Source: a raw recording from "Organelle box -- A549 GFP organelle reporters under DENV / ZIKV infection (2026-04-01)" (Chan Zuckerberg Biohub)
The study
Live A549 human lung adenocarcinoma cells, each well carrying one GFP-tagged organelle marker (SEC61B, TOMM20, EEA1 or CLTA), were imaged in 3D on a spinning-disk confocal without virus or with Dengue or Zika virus, in two replicate wells per condition.

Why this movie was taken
It is one of 16 uninfected control fields for the EEA1 marker (wells C1 and C2; this is C1), to be compared with Dengue and Zika fields shown at the same fixed contrast. Left panel: GFP-tagged EEA1, a marker for early endosomes, as a maximum projection that may not span the full cell depth, reduced in size, gamma 0.7; the brightest parts can saturate. Right panel: label-free phase of the same field, one plane. No nuclear, membrane or infection channel is shown. Scale 0.352 µm per pixel. There are only 4 frames, at 0, 6, 12 and 18 h after the first frame, so cells can move, divide or detach unseen between frames. No bleaching, drift or focus correction was added. The field was not chosen for what it shows and may be uneventful.

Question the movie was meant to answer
Without virus, do the EEA1 signal and the cells' number, shape and arrangement change over 18 h, and if so how?

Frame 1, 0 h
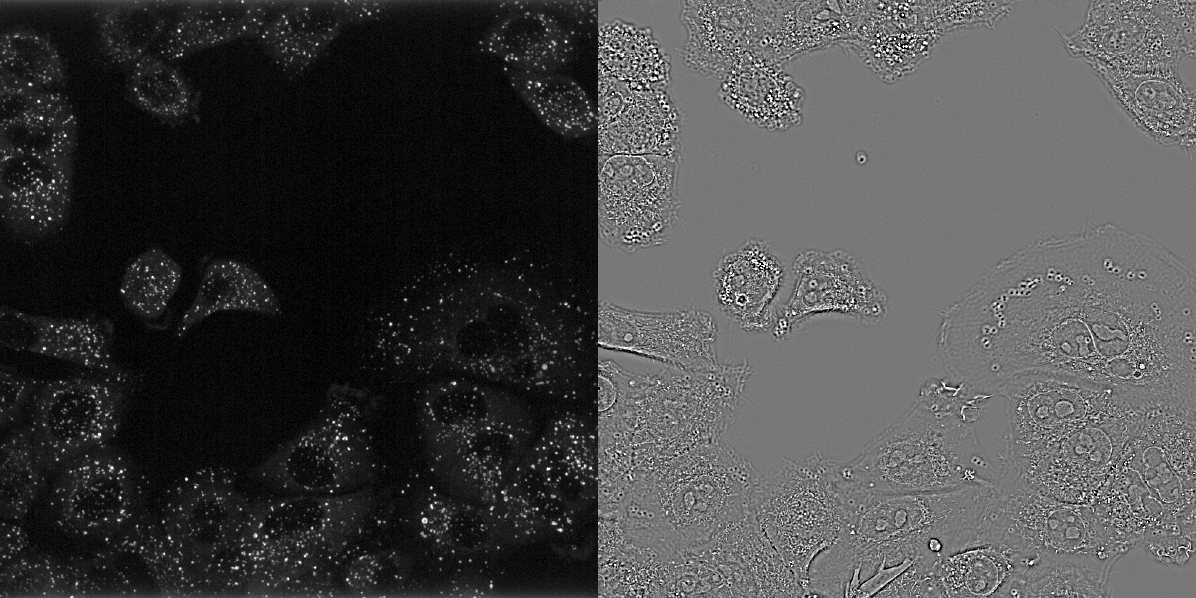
These A549 cells, an epithelial line from a lung adenocarcinoma, carry GFP on EEA1, a tether on early endosomes. EEA1 is known to cycle between cytosol and membrane: active Rab5 and the lipid PI3P recruit it to endosomes [PMC12162657], where it captures incoming vesicles for fusion. Cargo is then recycled or passed on toward lysosomes. Dengue and Zika viruses enter through this endocytic route [PMC2592694, PMC7069030], so this uninfected field sets the baseline for how much endosomes and cells change on their own over 18 h.

The early-endosome system looks intact and dispersed. Each cell holds many separate EEA1 puncta, mostly about 1 µm across or less, around a dark nucleus, over a faint haze that is probably unbound cytosolic EEA1. A few bodies are larger: one near 2 µm lies beside the broad cell's nuclei, and another sits among puncta crowded to one side of a lower-island nucleus. Endosome spacing follows cell spreading: puncta are crowded in the two small cells isolated in the gap, but reach far outward in the broad, thin cell across the gap from them. That cell has two large nuclei pressed together, apparently a smaller third, and a wide lamella with ring-like vesicles or droplets that EEA1 does not obviously outline.

The culture is subconfluent, with epithelial islands surrounding open substrate, leaving room to migrate and divide. Most cells are attached and spread, with no clear mitotic figure.

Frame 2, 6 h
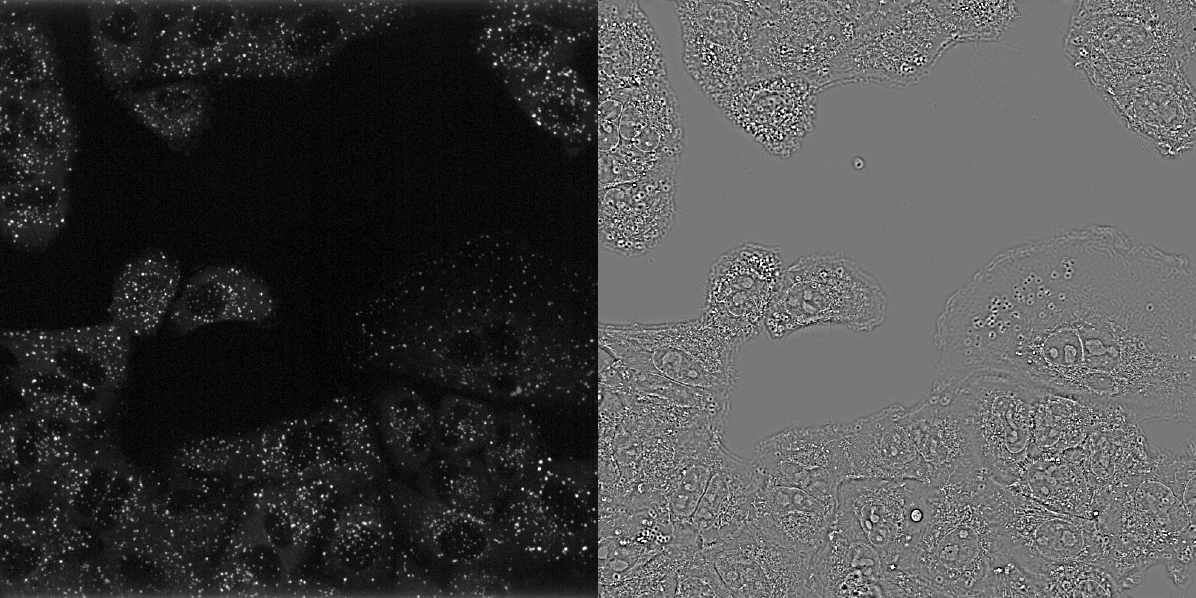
The epithelial islands have spread and closed ranks, raising cell cover from about 66 to 71% of the field, while their early endosomes remain many separate EEA1 puncta. The slit beneath the elongated cell at the left island's edge has filled. The lower island has replaced its ragged border and ruffled protrusion with a smoother, more continuous front. Migration and spreading are part of this, and division probably is too: at the lower front, and again in the cells behind the left edge, a close, matched pair of nuclei lies about where one nucleus stood before. The divisions themselves fell between frames. The smooth, concave stretches of margin suggest tension shared between neighbours, probably through actin and myosin.

The two small cells in the gap now abut. One has elongated and touches the left island, while the other has withdrawn its pointed tail and rounded its outer edge. Both keep dispersed puncta, so reshaping has not collapsed the endosome network.

In the broad cell, the ring-like vesicles have moved from a peripheral arc into a scattered group between lamella and nuclei. Its brightest perinuclear EEA1 puncta have dimmed by about 40%, while those in the islands below barely change, so bleaching or a lamp change is unlikely. Thinning, less membrane-bound EEA1 or a local focus difference could explain the dimming. Without virus, layout and single-cell signal thus already vary.

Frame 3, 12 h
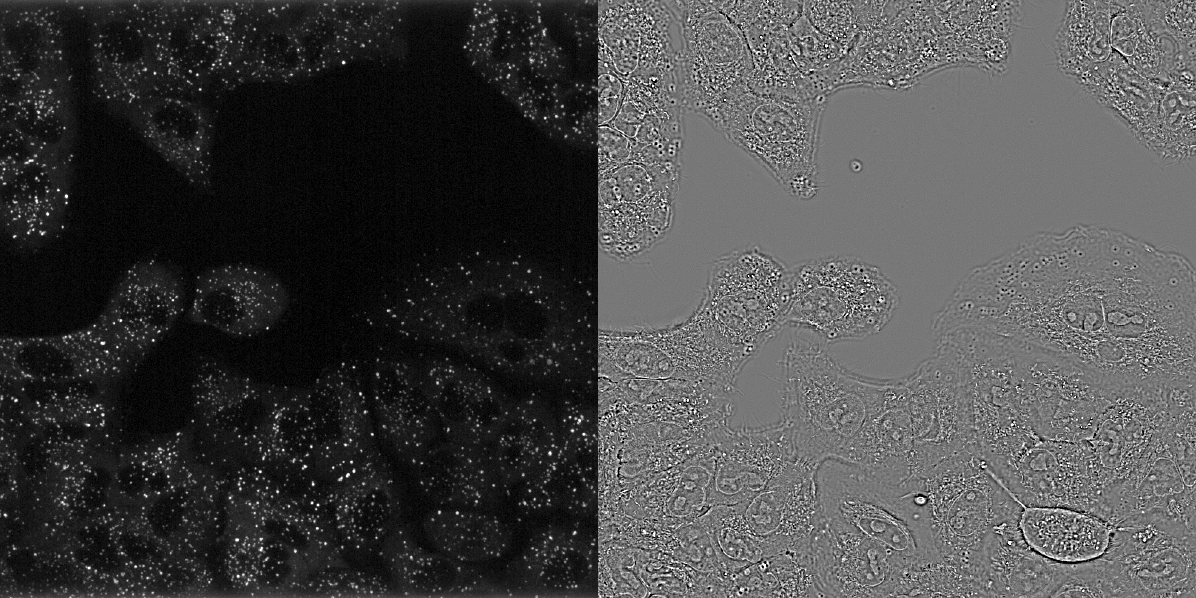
The lower epithelial island keeps advancing into open substrate, and the early endosomes travel with its cells as separate EEA1 puncta. A cell at its front has nearly or just reached the isolated pair, leaving a small pocket of about 200 µm² between the islands. The upper islands advance too: the gap between them has almost sealed, and a cell at their margin now stretches to a point. The pair's inner cell has broadened its contact with the left island along a smooth concave margin. Its puncta lie around the nucleus and toward that contact, leaving mostly haze at its free end, so endosome placement shifts as cells reshape.

The broad cell's perinuclear EEA1 puncta recover to about 80% of their starting brightness. That makes lasting loss of EEA1 less likely as the cause of the earlier dimming; changed thickness or focus remains possible. Its ring-like vesicles are smaller and fainter, but many remain, strung in an arc nearer the lamella's edge.

In the lower island, one cell is now thick and oval, tethered by thin processes, where a flat cell with a clear nucleus lay before. Its puncta are faint but dispersed, and neither a nuclear outline nor a nuclear shadow in the EEA1 haze is visible. This fits entry into mitosis, when cells round up on retraction fibres [PMC9106588], but detaching cells can look similar [PMC10165398] and thickness can hide a nucleus, so its fate is open.

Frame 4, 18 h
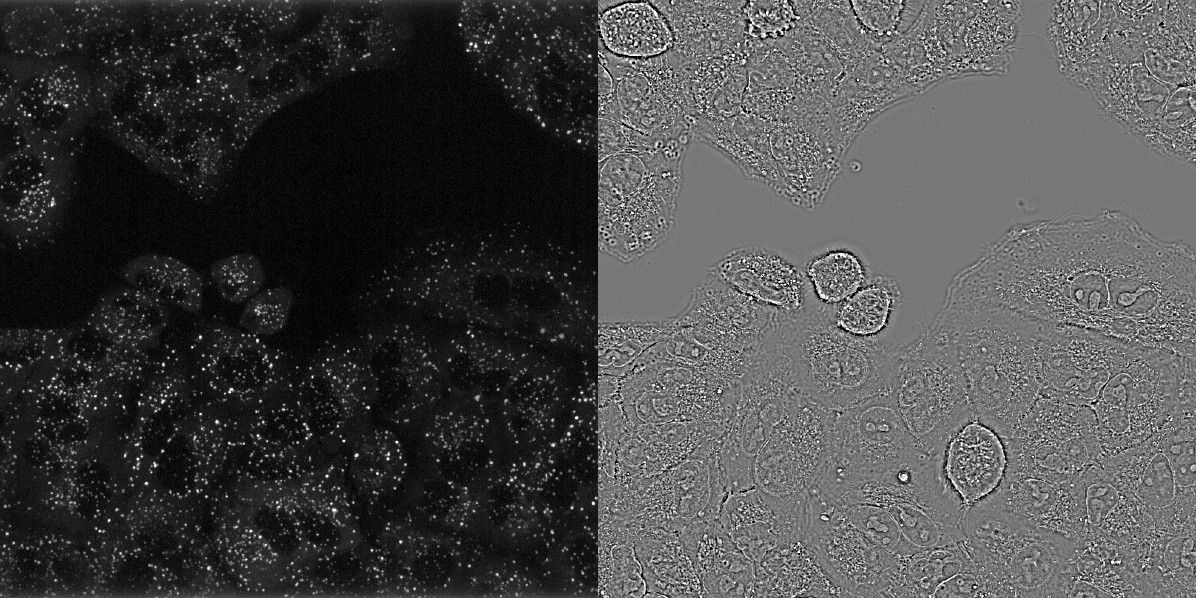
The growing islands have now merged around the former pocket: cells from the lower and left islands fill it as one sheet, by migration and spreading plus proliferation. Visible nuclei have risen from about 30 to nearly 60 since the first frame, while cell cover grew only from 66 to 83%, so most cells are packed more tightly; inflow across the field edges adds an unknown share. The outer cell of the isolated pair has very probably divided. In its place sit two small, rounded cells of nearly equal area, each carrying half of its total EEA1 signal and about 20 puncta, against some 50 in the single cell before. That is what near-equal sharing of endosomes between daughters predicts, although the division itself fell between frames. Beside them, a bean-shaped cell and a flatter one occupy the inner cell's place; their lineage is unclear.

The small cells' puncta are crowded centrally, probably because they have not respread; in flat neighbours, puncta ring the nuclei or scatter widely. More thick, rounded cells now appear in the upper islands. The oval cell in the lower island is probably not the earlier one: it lies about 40 µm away, where a flat cell was expected, and its puncta are brighter. Flat, nucleated cells now occupy the earlier oval cell's place, so that cell may have divided and respread.

The broad cell's perinuclear EEA1 puncta are close to their starting brightness, and its ring-like vesicles are now mostly gone. Over 18 h without virus, cell arrangement and number change substantially. EEA1 stays punctate and dispersed with unchanged typical punctum brightness, while puncta per cell area rise by about a quarter.

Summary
EEA1 is known to be recruited from the cytosol by active Rab5 and PI3P to early endosomes [PMC12162657], where it tethers vesicles for fusion. In these A549 cells, it marks many separate endosomes over a faint haze that is probably unbound protein. At 0 h, epithelial islands surround open substrate that holds two small isolated cells. By 6 h the islands have smoother fronts, close pairs of nuclei suggest recent divisions, and the isolated cells abut each other and the left island. By 12 h the lower island has advanced, leaving only a small pocket between it and the left island; the upper islands have almost joined, and one lower cell has become thick and oval. By 18 h the islands have joined across the pocket, two small rounded cells, very probably daughters, replace the outer isolated cell, and more thick, rounded cells stand in the upper islands. Throughout, endosomes travel with their cells and rearrange with cell shape: spread wide in flat cells, crowded in compact ones, without collapsing into one cluster.

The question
Largely answered for this field. Without virus, the EEA1 pattern stays punctate and dispersed in all four frames. Typical punctum brightness is unchanged and mean signal over cells rises by less than 10%, but puncta per cell area rise by about a quarter as cells pack together; two other control fields rise by roughly 10 and 25%. One broad cell's perinuclear puncta dim by about 40% at 6 h and largely recover. Cell arrangement changes clearly: cover rises steadily, 66, 71, 77 and 83% of the field, as islands advance and merge. Shape changes too, with spreading at the fronts and rounding at 12 and 18 h. Visible nuclei roughly double, from about 30 to nearly 60 by eye, but migration across the field edges and unseen divisions prevent an exact count of births. The projection may miss part of the cell depth, and fields of one well are not independent.

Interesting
1. The broad cell keeps two large nuclei, with the same nucleoli, for 18 h without dividing, and apparently a smaller third nucleus. It may be polyploid after failed cytokinesis or fusion. I am fairly sure of multinucleation, unsure of its origin. DNA and membrane labels with frames every few minutes would test this.

2. That cell's ring-like vesicles form a peripheral arc at 0 h, scatter inward by 6 h, are smaller and fainter but still numerous at 12 h, and are mostly gone by 18 h. They could be macropinosomes that matured past the EEA1 stage, or lipid droplets being consumed. Their gradual loss is fairly clear, though focus may contribute; their identity is a guess. Fluorescent dextran, a neutral-lipid dye and LAMP1 would separate these.

3. Thick, rounded cells appear at 12 and 18 h. The oval cells of the two frames are probably different cells, and the first had been flat 6 h earlier and left flat cells in its place. Together with its lack of a visible nucleus and its thin tethers, this suits mitosis; extrusion or detachment is not excluded. Confidence is moderate for that cell and low for the others. Crowding is not required, since rounded cells in a sparser control field at 0 h were gone by 6 h. Faster imaging with DNA and caspase reporters would decide.

4. The two daughter-like cells at 18 h each hold half of the EEA1 signal the outer cell had at 12 h. This is good evidence for division with near-equal endosome sharing, though from one cell. Following several divisions with frames every few minutes would show whether equal sharing is general.

